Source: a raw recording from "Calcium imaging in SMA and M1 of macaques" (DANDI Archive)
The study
The authors image calcium in projection neurons in deep layers of the supplementary motor area (SMA) and primary motor cortex (M1) of four rhesus macaques, at rest or reaching to touchscreen targets for reward, to compare activity between conditions and test for synchrony and repeating sequences.

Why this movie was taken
It is one of many recordings in that collection and was not chosen for what it shows. Awake female macaque Q, 5 years old, SMA, during a reaching session; reach times are not in the file. GCaMP6f, delivered by AAV mainly to projection neurons, brightens as calcium rises with firing. One-photon head-mounted miniscope through an implanted gradient-index lens. Left: raw fluorescence, mostly out-of-focus glow. Right: same field, dF/F above each pixel's 25th percentile in this clip, diffuse background removed, black 0 to white +1.8%; fine speckle is noise, and tissue movement can outline vessels or steady spots. 200 frames, about 0.3 s apart (3 raw frames averaged), 0 to 59.64 s; brief events are blurred. The excerpt was placed around one randomly chosen event from the authors' table; one dropped frame was replaced. No motion or bleaching correction by the clip makers; scale not recorded; the view may be rotated or mirrored.

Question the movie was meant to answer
Which SMA neurons, if any, show calcium rises during this part of the session, when, and are any active together or in a repeated order?

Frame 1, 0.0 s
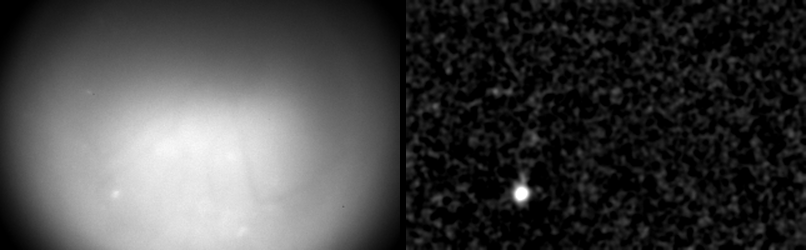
The tissue is deep-layer supplementary motor cortex of an awake macaque in a reaching session. Its projection neurons, many of them pyramidal cells, are known to send axons toward other motor areas, striatum, brainstem and spinal cord, and SMA activity often changes before and during self-initiated or sequential movements. When such a neuron fires, voltage-gated channels admit calcium, GCaMP6f binds it and brightens within tens to hundreds of milliseconds, then dims as the cell buffers and pumps calcium out. The signal therefore reports recent spiking, most readily bursts, without counting single spikes. The recording asks which cells become active, and whether any do so together or in a repeated order.

At the start, one neuron is already high in calcium: a compact, soma-like spot saturates the dF/F map and coincides with a bright point in the raw fluorescence. It has probably just fired a burst, though its onset precedes the clip. A faint streak leaving it could be a proximal dendrite. Another bright point in the raw view has no matching dF/F rise, so it may be a labelled cell near its baseline. Elsewhere nothing clearly exceeds noise; silent, weakly labelled or out-of-focus neurons would all look like this.

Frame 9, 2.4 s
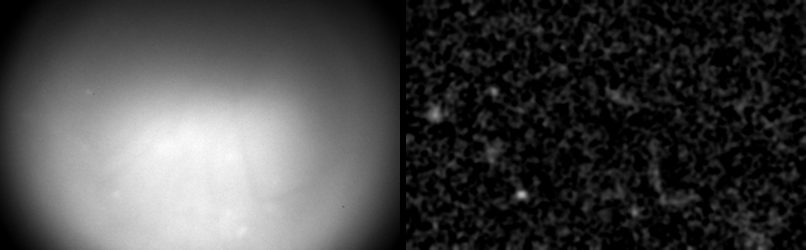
The first neuron is clearing its calcium. Its soma dims step by step from saturation to a modest residue by 2.4 s with no visible second rise, so its strong firing had probably ended near the start. The decline takes longer than GCaMP6f's usual fall after a single spike, which suits recovery from a burst, perhaps with some sparse firing continuing. The streak beside it is lost in noise by 0.9 s, compatible with a thin dendrite but not proof of one.

A second neuron probably becomes active as the first recovers: a compact spot is clear by 1.5 s and persists at 2.4 s, weaker and blurrier, as from a smaller response or a cell out of focus. One such succession does not establish a sequence.

At 2.4 s the bent outline follows a vessel, indicating slight tissue movement or a blood-volume change. The small spot over a steady raw point, and the diffuse patch between the two cells, are therefore uncertain as activity.

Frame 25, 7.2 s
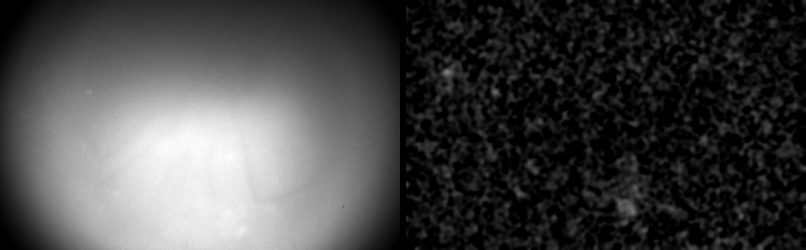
Two more SMA neurons probably fire in overlapping windows while the first is still clearing calcium. A broad, soma-like source is absent at 2.4 s, rises by 3.3 s and is brighter at 3.9 s, so calcium entry probably outpaced removal until about then. It fades sharply by 4.8 s, suggesting a short burst. A small, sharper neighbour, already faint at 2.4 s, brightens over the same period but decays more slowly, perhaps because its firing tapers off. Neither follows the vessel outline, so activity explains them better than movement.

The first neuron's residue lasts to about 5.7 s. The second spot and the diffuse patch both weaken at 3.3 s, return faintly at 3.9 s and vanish by 4.8 s, so shared input or a small focus shift could link them.

By 6.3 s the visible cells are near baseline. At 7.2 s a new, blurred patch appears beside the small neighbour's position, possibly a different, deeper cell starting to fire. One overlap does not establish synchrony or a repeated order.

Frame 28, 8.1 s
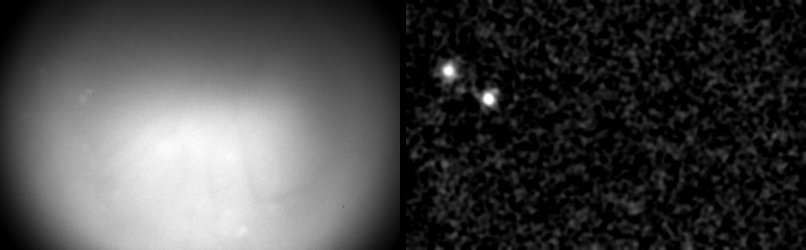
Two nearby SMA neurons fire strongly in quick succession while the weak, blurred source seen at 7.2 s returns toward baseline. The first of this pair may already be rising at 7.2 s, is clear at 7.5 s, saturates by 7.8 s and stays saturated, so spiking probably continued for several hundred milliseconds. A dimmer lobe beside its soma at 7.5 and 7.8 s could be a proximal dendrite or a blurred neighbour.

The second is undetectable at 7.8 s and saturated by 8.1 s, as expected from an abrupt burst. A new glow also appears there in the raw view, next to a steady bright point but offset from it, so this is probably a separate cell. Vessels show no matching outlines, and such staggered onsets argue against movement.

Both cells are now high together, but their onsets differ by roughly 0.6 s. Shared input during a movement could recruit them in turn, as could chance; one pairing cannot show a repeated order.

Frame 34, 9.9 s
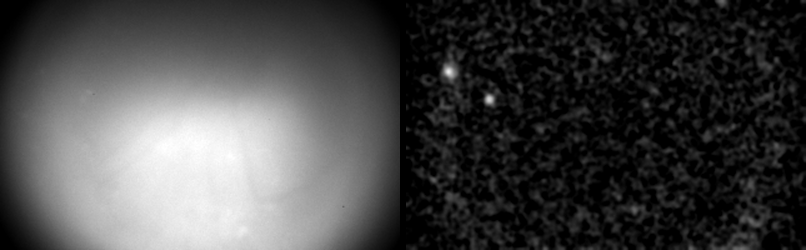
Both neurons are now clearing calcium, but on different courses. The first-rising cell dims from saturation to a plateau-like intermediate level by about 9.0 s and is still elevated at 9.9 s, slower than GCaMP6f's usual fall after a brief event, so sparse firing probably continues. The second cell falls until 8.7 s, brightens to saturation again at 9.0 s and then fades over the next second, a pattern best explained by a second short burst. The first cell does not rebound with it, which argues against movement or shared input locking their firing.

A small lobe beside the second soma recurs until 9.6 s, then is lost. It lies toward the steady raw point noted earlier, so it could be modest activity in that adjacent cell, a proximal dendrite or slight displacement.

A diffuse patch emerges near the dim field edge by 9.6 s; without a soma-like shape, it is not convincing activity. No additional neuron clearly joins the pair.

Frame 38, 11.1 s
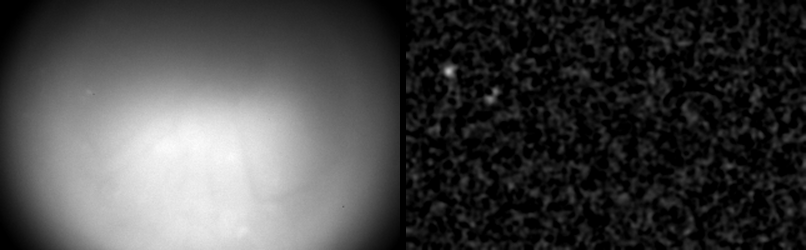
The pair continues to return toward rest, and its two members are drifting further apart. The second cell loses most of its remaining calcium by 10.8 s and leaves only a faint residue at 11.1 s, as expected if its firing stopped after the second burst. The first cell dims only slightly and is still clearly elevated more than three seconds after its onset. Occasional spikes probably keep topping up its calcium, though slow clearance after a large load could contribute.

The lobe beside the second soma was not permanently lost: it returns at 10.2 s and stays weak but fairly steady while the soma fades. That makes a dendrite sharing the soma's calcium less likely. Because it overlies the steady raw point, weak activity in a neighbouring cell and slight tissue displacement both remain possible.

A faint tail from the first soma at 10.5 and 10.8 s could be a dendrite, but is gone by 11.1 s. The edge patch also fades, and no new neuron clearly joins.

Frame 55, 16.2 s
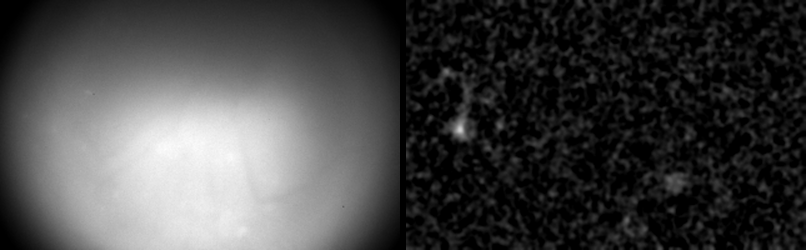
The pair's first cell probably fires a little more, its partner bursts again, and then a different neuron becomes active as the pair quiets. Calcium in the first cell stops falling and climbs modestly from 11.4 s, staying raised until about 12.6 s. The second cell's soma, almost lost in noise at 12.0 s, rises by 12.6 s, stays high to 13.5 s and fades to a weak residue by 15.3 s, so it fires in separate bouts. The first cell's change is small and gradual, so it only hints at the earlier order. The side lobe remains faintly visible at 12.0 s without the soma, which favours a neighbouring source over a dendrite.

The first cell is still raised at 15.3 s and weakly so at 16.2 s. More than seven seconds of signal makes slow clearance alone unlikely and sustained, tapering firing more likely.

The new neuron's soma appears at 15.9 s and at 16.2 s tapers into a long process, probably a pyramidal cell's apical dendrite carrying calcium too, though an overlapping vessel or neurite is possible. Two distant, blurred patches appear alongside it: perhaps deeper cells sharing its input, or out-of-focus fluctuation. The neuron that was bright when the clip began also shows a weak rise at about 15 s.

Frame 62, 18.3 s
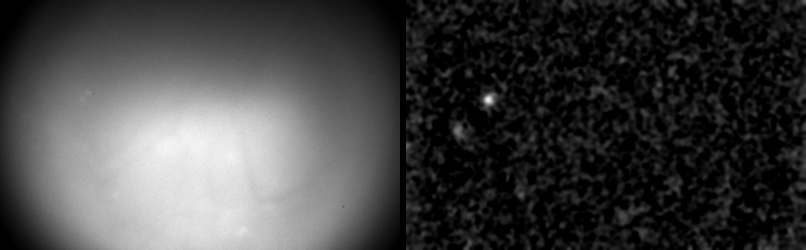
The tapered neuron's calcium falls as what is probably the second cell of the earlier pair bursts again. The burst is abrupt: its small soma is absent at 17.4 s, saturated at 17.7 s and only beginning to dim by 18.3 s. It sits beside the same steady raw point, and a faint side lobe returns briefly at 17.7 s. If this is that cell, its bouts near 8.1, 9.0, 12.9 and 17.7 s are irregular, more like intermittent drive than a fixed rhythm.

The tapered neuron stays high until 16.8 s, then drops to a weak residue that lingers to 18.3 s, perhaps with some sparse firing. Its long process is lost sooner, leaving only a short stub, as expected if a thin dendrite clears calcium quickly, though its weaker signal also reaches noise first.

The larger distant patch peaks at 16.5 s and disappears by 17.7 s. This overlap makes a deeper, co-active cell plausible, but one coincidence cannot establish shared input. The other patch only flickers.

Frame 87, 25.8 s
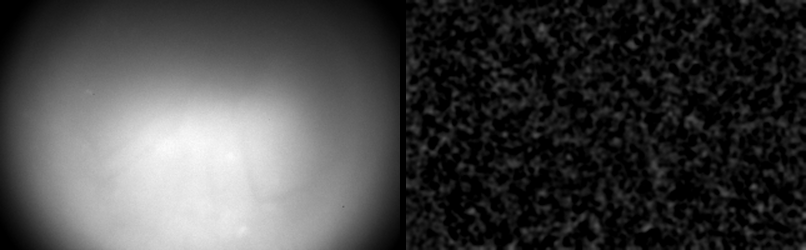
Both active SMA neurons return to rest, then the tapered neuron probably fires a second, somewhat smaller bout. The bursting cell, still bright at 18.3 s, is faint by 19.5 s and close to noise by 20.7 s, as expected for clearance without another comparable burst, though a brief one between sampled moments could be missed. The tapered neuron's residue flickers at 20.4 s and is almost gone by 21.6 s; calcium then rises again at its soma from 21.9 s, is highest between 22.2 and 22.8 s and fades by 24.6 s. This peak is only about a fifth below that of the first bout, yet no clear long process reappears, perhaps because the dendrite carries less calcium or sits below noise.

A blurred patch nearby flashes at 20.7 s and again at 22.2 s but is absent in between. Such isolated flashes suit a slight tissue shift or blood-volume change better than a deeper cell's calcium transient, especially as a vessel outline appears at 22.2 s; weak activity remains possible.

By 25.8 s no neuron clearly exceeds noise. The tapered neuron's return without a clear burst from the other cell gives no support for a fixed order.

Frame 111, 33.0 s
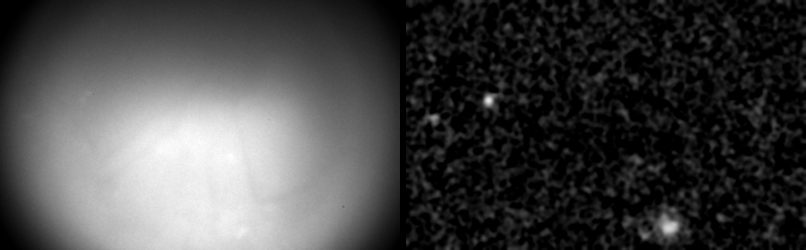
Several SMA neurons leave rest one after another, and two of them fire clearly: the repeatedly bursting cell of the earlier pair, then a separate neuron. Calcium first rises in a soma-like source over a steady raw point. It is weak at 27.0 s, clearest at 28.2 s and leaves a small residue until about 33 s, a modest bout perhaps followed by sparse firing.

From about 29.7 to 30.0 s two well-separated weak sources rise nearly together. One, in the dim periphery, lies where the clip's second spot appeared at 1.5 s; the other adjoins another bright raw point. Shared input is possible, but a diffuse edge patch brightens too, so slight tissue movement could contribute.

The bursting cell, quiet since about 20 s, begins to rise at 31.8 s, saturates at 32.1 to 32.4 s and is already fading at 33.0 s. Its former partner stays at baseline throughout. A different, broader soma, far across the field, becomes visible at 32.4 s and is strongest at 33.0 s with a blurred halo, as from a cell slightly out of focus. These two bursts start about 0.6 s apart and have different time courses, so their overlap at 33.0 s does not establish synchrony.

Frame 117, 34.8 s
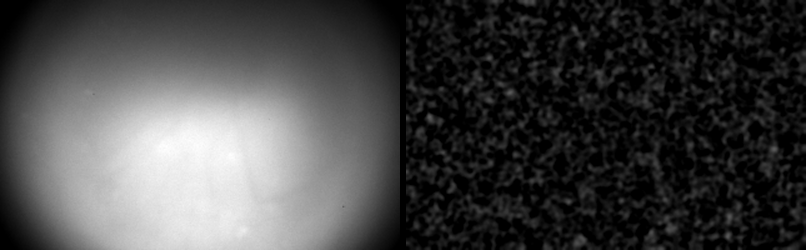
The active SMA neurons stop firing strongly and clear their calcium, bringing the visible population back near rest. The bursting cell dims from 33.0 s, is faint by 33.9 s and is almost lost in noise by 34.8 s. Its fall to half takes roughly a second with no clear second rise, which fits one short burst and contrasts with the sustained elevation its former partner showed earlier.

The separate, haloed neuron also fades from its peak at 33.0 s, a little more slowly, and leaves a weak residue to about 34.8 s. An irregular extension beside its soma remains visible until about 34.2 s, perhaps a proximal dendrite or blurred neighbour, but it is close to noise. The weak source in the dim periphery, present since about 30 s, declines too and is near noise by 33.9 s.

These sources decay together, but similar sensor and calcium-clearance kinetics could produce that; shared decay does not show shared input. No new neuron clearly joins.

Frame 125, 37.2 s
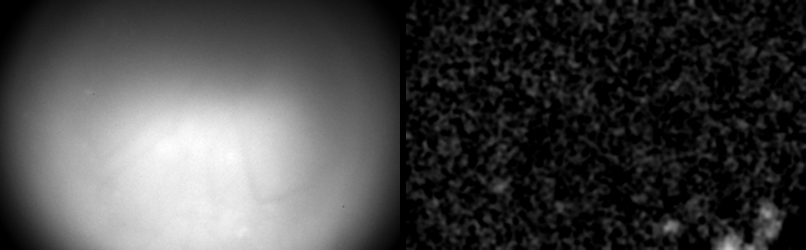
The visible SMA population stays near rest for about a second and a half, then one neuron becomes active again. At 35.1 s only a faint bent outline along the vessel appears, better explained by tissue movement or a blood-volume change than by firing. No soma-like source is clear through 36.3 s.

By 36.6 s a soma has brightened abruptly; it is strongest at 36.9 s and somewhat dimmer at 37.2 s, as expected from a short, modest burst. It occupies the place of the haloed neuron that fired at 33.0 s, so this is probably the same cell responding a little less strongly. It is not the repeatedly bursting cell of the earlier pair, which lies far across the field and stays at baseline.

Two broad, irregular patches near the dim field edge appear with it, and one is larger by 37.2 s. They could be deep or out-of-focus activity, but they lack soma outlines, and changing background or small shifts at that brightness gradient would look similar. This joint onset is therefore weak evidence for synchrony. A faint, distant spot flickers near noise and cannot confidently be called active.

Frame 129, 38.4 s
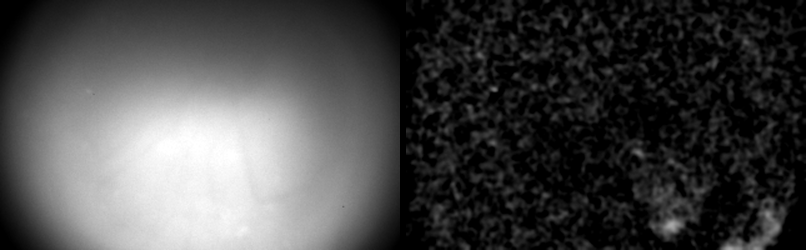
The haloed neuron that fired at 33.0 s and again at 36.9 s probably bursts once more after clearing much of its calcium. Its source fades through 37.5 and 37.8 s and is almost lost in noise at 38.1 s, then returns at the same place by 38.4 s. An abrupt rise after a fall of about a second suggests renewed spiking, not slow clearance, though the response is well below saturation.

A faint haze spreads from this soma toward the vessel at 38.4 s. It could be calcium in the cell's own dendrites or blurred neighbouring processes, but it has no clear dendritic shape. The out-of-focus glow brightens across the whole field at about this time and the image shifts very slightly, so a background, blood-volume or tissue-position change explains the haze at least as well.

The two edge patches have joined into a curved band along the field boundary, already past its brightest, that stays bright while the soma falls and recovers. The raw glow there rises more than in the field's centre, which makes changing background or tissue displacement more likely than neuronal firing, and weakens the earlier hint of co-activity.

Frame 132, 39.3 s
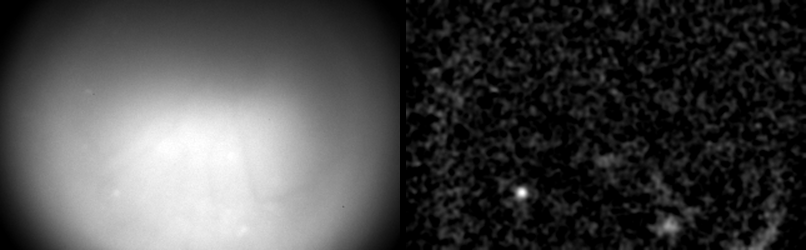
The neuron that was already bright when the clip began fires again, abruptly, while the haloed cell is recovering. Its soma is near noise in dF/F at 39.0 s and saturates at its centre by 39.3 s, and a bright point strengthens at the matching place in the raw view. So fast and compact a rise, without a vessel outline, is best explained by a burst, not by movement. Its position matches the opening neuron's, so this is almost certainly the same cell after more than half a minute without a strong burst; the response is less than half as large as the signal with which the clip opened.

The haloed cell reaches its peak at 38.7 s, confirming renewed calcium entry, then dims through 39.3 s. Its surrounding haze is mostly gone by 39.0 s, before the soma clears. Fast-clearing fine processes could do this, but so could a brief background change. The edge band also weakens without any soma emerging.

The two cells start roughly 0.9 s apart, so their overlap reflects lingering calcium more than joint onset. A faint patch between them is too close to noise to count as activity.

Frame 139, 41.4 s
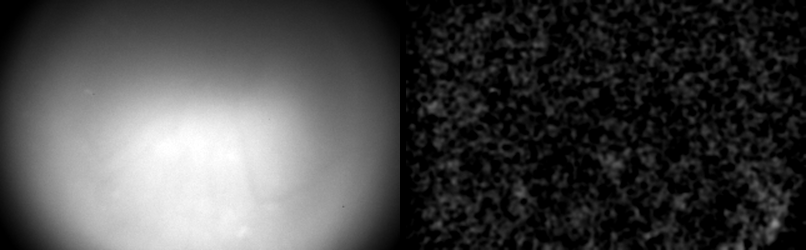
Three SMA sources now return toward rest, one of them newly convincing. The blurred patch between the two active cells, which I called too close to noise at 39.3 s, strengthens at 39.6 s and holds its place through 40.2 s, so it is probably a deeper or out-of-focus neuron. It leaves only a faint residue by 41.4 s.

The opening neuron dims from saturation to half in about a second, and its raw bright point fades too. A weak residue remains at 40.8 to 41.4 s without a clear second rise, so one short burst fits best, perhaps with a few later spikes. The haloed cell declines more slowly from its 38.7 s peak, still clear at 40.2 s and near noise by 41.4 s, perhaps with a little continued spiking.

The blurred source and the opening neuron begin to rise within about 0.3 s of each other, compatible with shared input, but one near-coincidence could be chance. The edge band persists as the cells quiet; a small spot within it at 41.4 s is not yet convincing activity.

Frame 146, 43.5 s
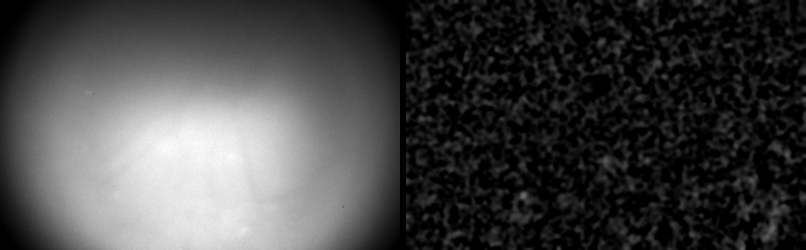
The visible SMA population stays close to rest, with the opening neuron probably the one still weakly active. Its residue, barely above noise at 41.4 s, strengthens by 42.0 s, dims by 42.6 s, is sharpest at 42.9 s and remains weakly visible at 43.5 s. A few spikes in two small bouts could produce this, because each small calcium load would clear within about a second. The same cell fired clearly at 39.3 s, so low-rate firing after its burst is more plausible than a slight displacement of its labelled soma, though these changes are only modestly above noise.

The blurred source from the previous episode is still faintly visible at 41.7 s, is largely lost by 42.6 s and is hinted at again at 43.5 s, too weakly to call renewed firing. The spot within the edge band never develops into a separate soma. The band instead shrinks to a short, elongated streak and fades, which continues to favour displacement or changing background there. No strong burst or convincing joint onset appears, so this interval adds no support for a repeated order.

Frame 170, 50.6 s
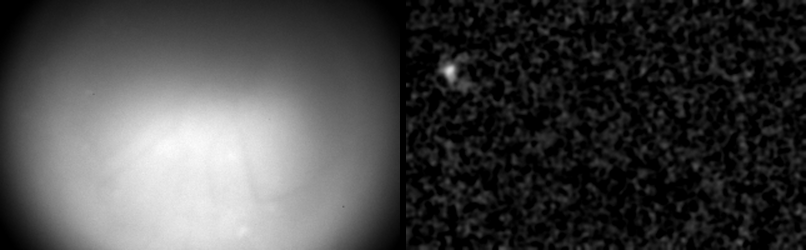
Activity stays sparse for about six seconds, with small responses in two known cells, and then the first cell of the earlier pair fires a burst. Its source, toward the dim periphery, is undetectable at 49.5 s and bright by 50.6 s, with no matching vessel outline, so calcium entry explains it better than movement. Its position matches the cell that stayed active from 7.5 s, and a fainter lobe lies on the same side of the soma as then, so a proximal dendrite is plausible.

Before that, the opening neuron is lost at 44.7 s, returns weakly by 45.9 s, is clearest at 46.2 s and lasts to 47.4 s, which suggests occasional spiking. The pair's second cell then fires a modest, brief bout: it rises at 47.7 s, peaks at 48.0 s at about half the size of its 17.7 s burst and fades over the next second. The first cell shows no rise with it and bursts only about two and a half seconds later, the reverse of the order seen near 8 s. A weak spot near another bright raw point at 48.9 to 49.5 s could be a further, modestly active cell.

A shifting diffuse patch and isolated single-moment spots elsewhere are not convincing activity. The burst at 50.6 s has no clear partner, so it supports neither synchrony nor a repeated order.

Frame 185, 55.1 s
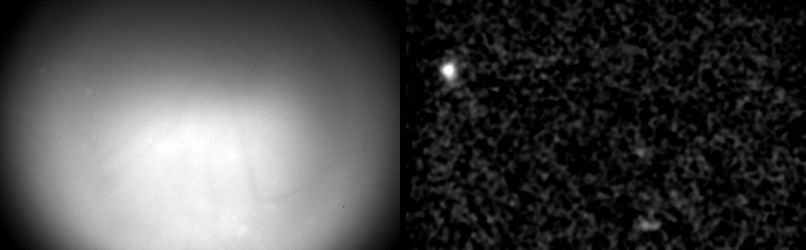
The pair's first cell clears part of its calcium from the burst at 50.6 s, then fires a second, stronger one. Its soma dims and looks elongated at 51.5 s, and a weak plateau, less than half the first peak, remains from 52.1 to 53.6 s, perhaps kept up by sparse spikes. Calcium rises again at 53.9 s, saturates the map by 54.2 s and peaks at 54.5 s at about twice the first response. The soma is still saturated at 55.1 s, although its raw signal has already begun to fall. A new raw bright point at the matching place supports a real calcium rise.

The side lobe outlasts part of the first decay and returns on the same side at 54.2 to 54.5 s, as it did in this cell's burst near 7.8 s. Recurring with the soma in separate bursts favours a proximal dendrite, though a blurred neighbour remains possible.

At 54.5 s a weak spot appears by a steady raw point and is fainter at 55.1 s, when another small spot emerges near a different raw point. These could be modestly active cells, but a vessel outline at 53.6 s signals slight movement, so their overlap with the burst is weak evidence for synchrony.

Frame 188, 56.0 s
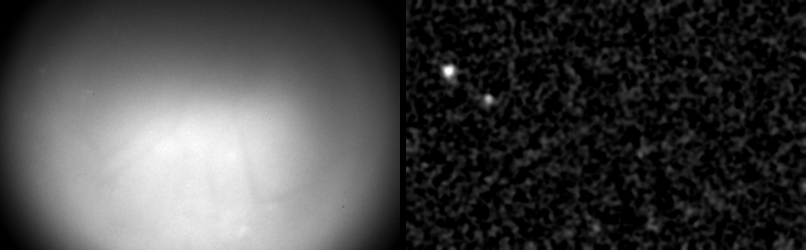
The pair's first cell is already clearing calcium from its large burst when the second cell starts to fire. The first soma still saturates the map at 56.0 s, but its saturated area has shrunk steadily since 54.5 s and its raw signal has dropped by about a third. That fall began with no partner active and without a second rise, so strong firing had probably ended by about 54.5 s. Its side lobe is near noise by 55.4 s while the soma stays bright, as expected if a thin proximal dendrite clears sooner or its weaker signal is lost first.

The second cell is near noise at 55.7 s and forms a compact, soma-like spot by 56.0 s, at the place where it burst near 8, 13, 18 and 32 s. With no vessel outline and no comparable jump in the first cell, firing explains it better than movement. It begins about two seconds after the first cell's rise, against 0.6 to 0.9 s near 8 s, so the order recurs with an unequal lag; their overlap reflects lingering calcium and does not show synchrony.

The weak spot seen at 55.1 s near another raw point fades by 55.7 s, and never becomes convincing activity.

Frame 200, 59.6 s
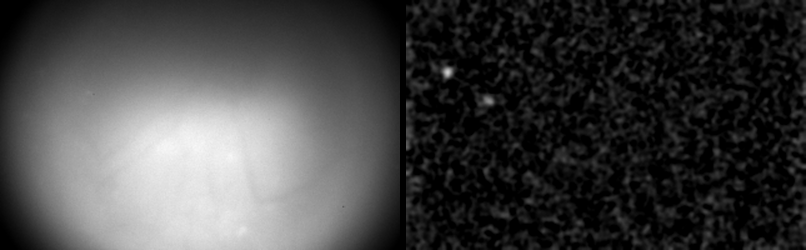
The pair's second cell climbs into one of its strongest bursts while the first stays active at a lower level. The second soma saturates at its centre by 56.6 s and peaks at 56.9 to 57.2 s, when a raw bright point strengthens at the matching place. The stepped climb from 56.0 s suggests repeated spiking for about a second, then clearance to a weak residue by 59.6 s with no second rise.

The first cell leaves saturation by about 57 s but stays clearly elevated to the end, five seconds after its burst. Sparse firing probably maintains its calcium, though slow clearance of a large load could contribute. The second cell now fades past it, so the two cells are not simply following a shared background change.

A blurred patch over a steady raw point appears by 57.2 s and is nearly lost at 58.4 s: weak activity or slight displacement.

The clip ends with overlapping but staggered responses. Across the minute, SMA neurons fire in irregular, individual bouts; their overlaps do not establish synchrony, a repeated order or a link to reaching.

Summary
Deep-layer SMA projection neurons admit calcium when they fire. GCaMP6f brightens with it and dims as the cell clears calcium, so each transient reports recent spiking. Most visible tissue stayed near baseline while a few neurons fired in irregular bouts, several of them repeatedly. The opening neuron was already high at 0.0 s, cleared over about six seconds, burst again at 39.3 s and was weakly active to about 47 s. Weaker sources followed at 1.5–4 s. A nearby pair then fired strongly: the first cell from about 7.5 s, staying elevated until about 15 s, and again from 50.6 and 53.9 s; the second at 8.1, 9.0, 12.6, 17.7 and 32 s, modestly at 48 s, and from 56.0 s. A tapered neuron was active around 16 and 22 s. A separate, haloed neuron fired at 33.0, 36.9 and 38.7 s. Activity was sparsest at 34.8–36.3 s and 43.5–50 s. Matching positions link each cell's bouts, and sources at most of these places also appear in a rest recording of the same field.

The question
Partly answered. Individual activity is clear: strong or compact rises are present at 0.0, 7.5–9.0, 12.6, 15.9, 17.7, 32–33, 36.6–38.7, 39.3, 48, 50.6, 53.9 and 56.0–56.9 s. Several weaker sources are uncertain because they overlie steady raw points or coincide with vessel outlines or edge changes.

Joint activity is mostly overlapping calcium with staggered onsets. Near-coincident onsets occur around 39.3 s (the opening neuron and a blurred source) and around 30 s (two weak sources, with possible movement), each once. The pair fired first cell then second twice, with lags of about 0.6–0.9 and 2 s, and perhaps a third time when a small rise in the first at 11.7 s preceded the second's burst at 12.6 s. But the second burst alone at 17.7, 32 and 48 s, and the first burst alone at 50.6 s. When the second cell's bursts are shifted to other times, about one shift in five gives as many followings of the three abrupt first-cell onsets within 2.5 s. In the rest recording, the first cell's one burst and the second cell's four occurred far apart. A repeated order is therefore hinted at, not established. Links to reaching cannot be tested.

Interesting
1. Neighbouring cells may use different firing modes. The pair's first cell stayed elevated for over seven seconds and later at least five, while the second mostly produced separate bouts that halved in one to two seconds. Buffering alone is a weak explanation: the first cell's large bursts here took about three seconds to halve, but a comparable one in the rest recording took about half as long. Sustained firing therefore seems more likely. I am moderately sure. Electrophysiology combined with imaging, or comparing decay after matched spike trains, would test it.

2. The pair may be loosely coupled during the task, through shared input or a connection. Confidence is low: their raw traces correlate at about 0.4 here and about −0.2 in the rest clip, but each rests on a handful of bursts. Motion-corrected extraction over whole sessions, tested against time-shifted spike trains and aligned to reaches, would show whether the order exceeds chance.

3. The tapered neuron showed a long process at 16.2 s, as its soma was still brightening, but none clearly in its bout at 22 s, whose peak was about a fifth smaller. In mouse layer 5 neurons, smaller somatic events often fail to appear in distal apical dendrites, probably when spikes come at low frequency (PMC6974354). The same could apply here, but confidence is low, since the process is clear for about one sample and a weak signal may be hidden in noise. Two-photon imaging of soma and dendrite together would test it.

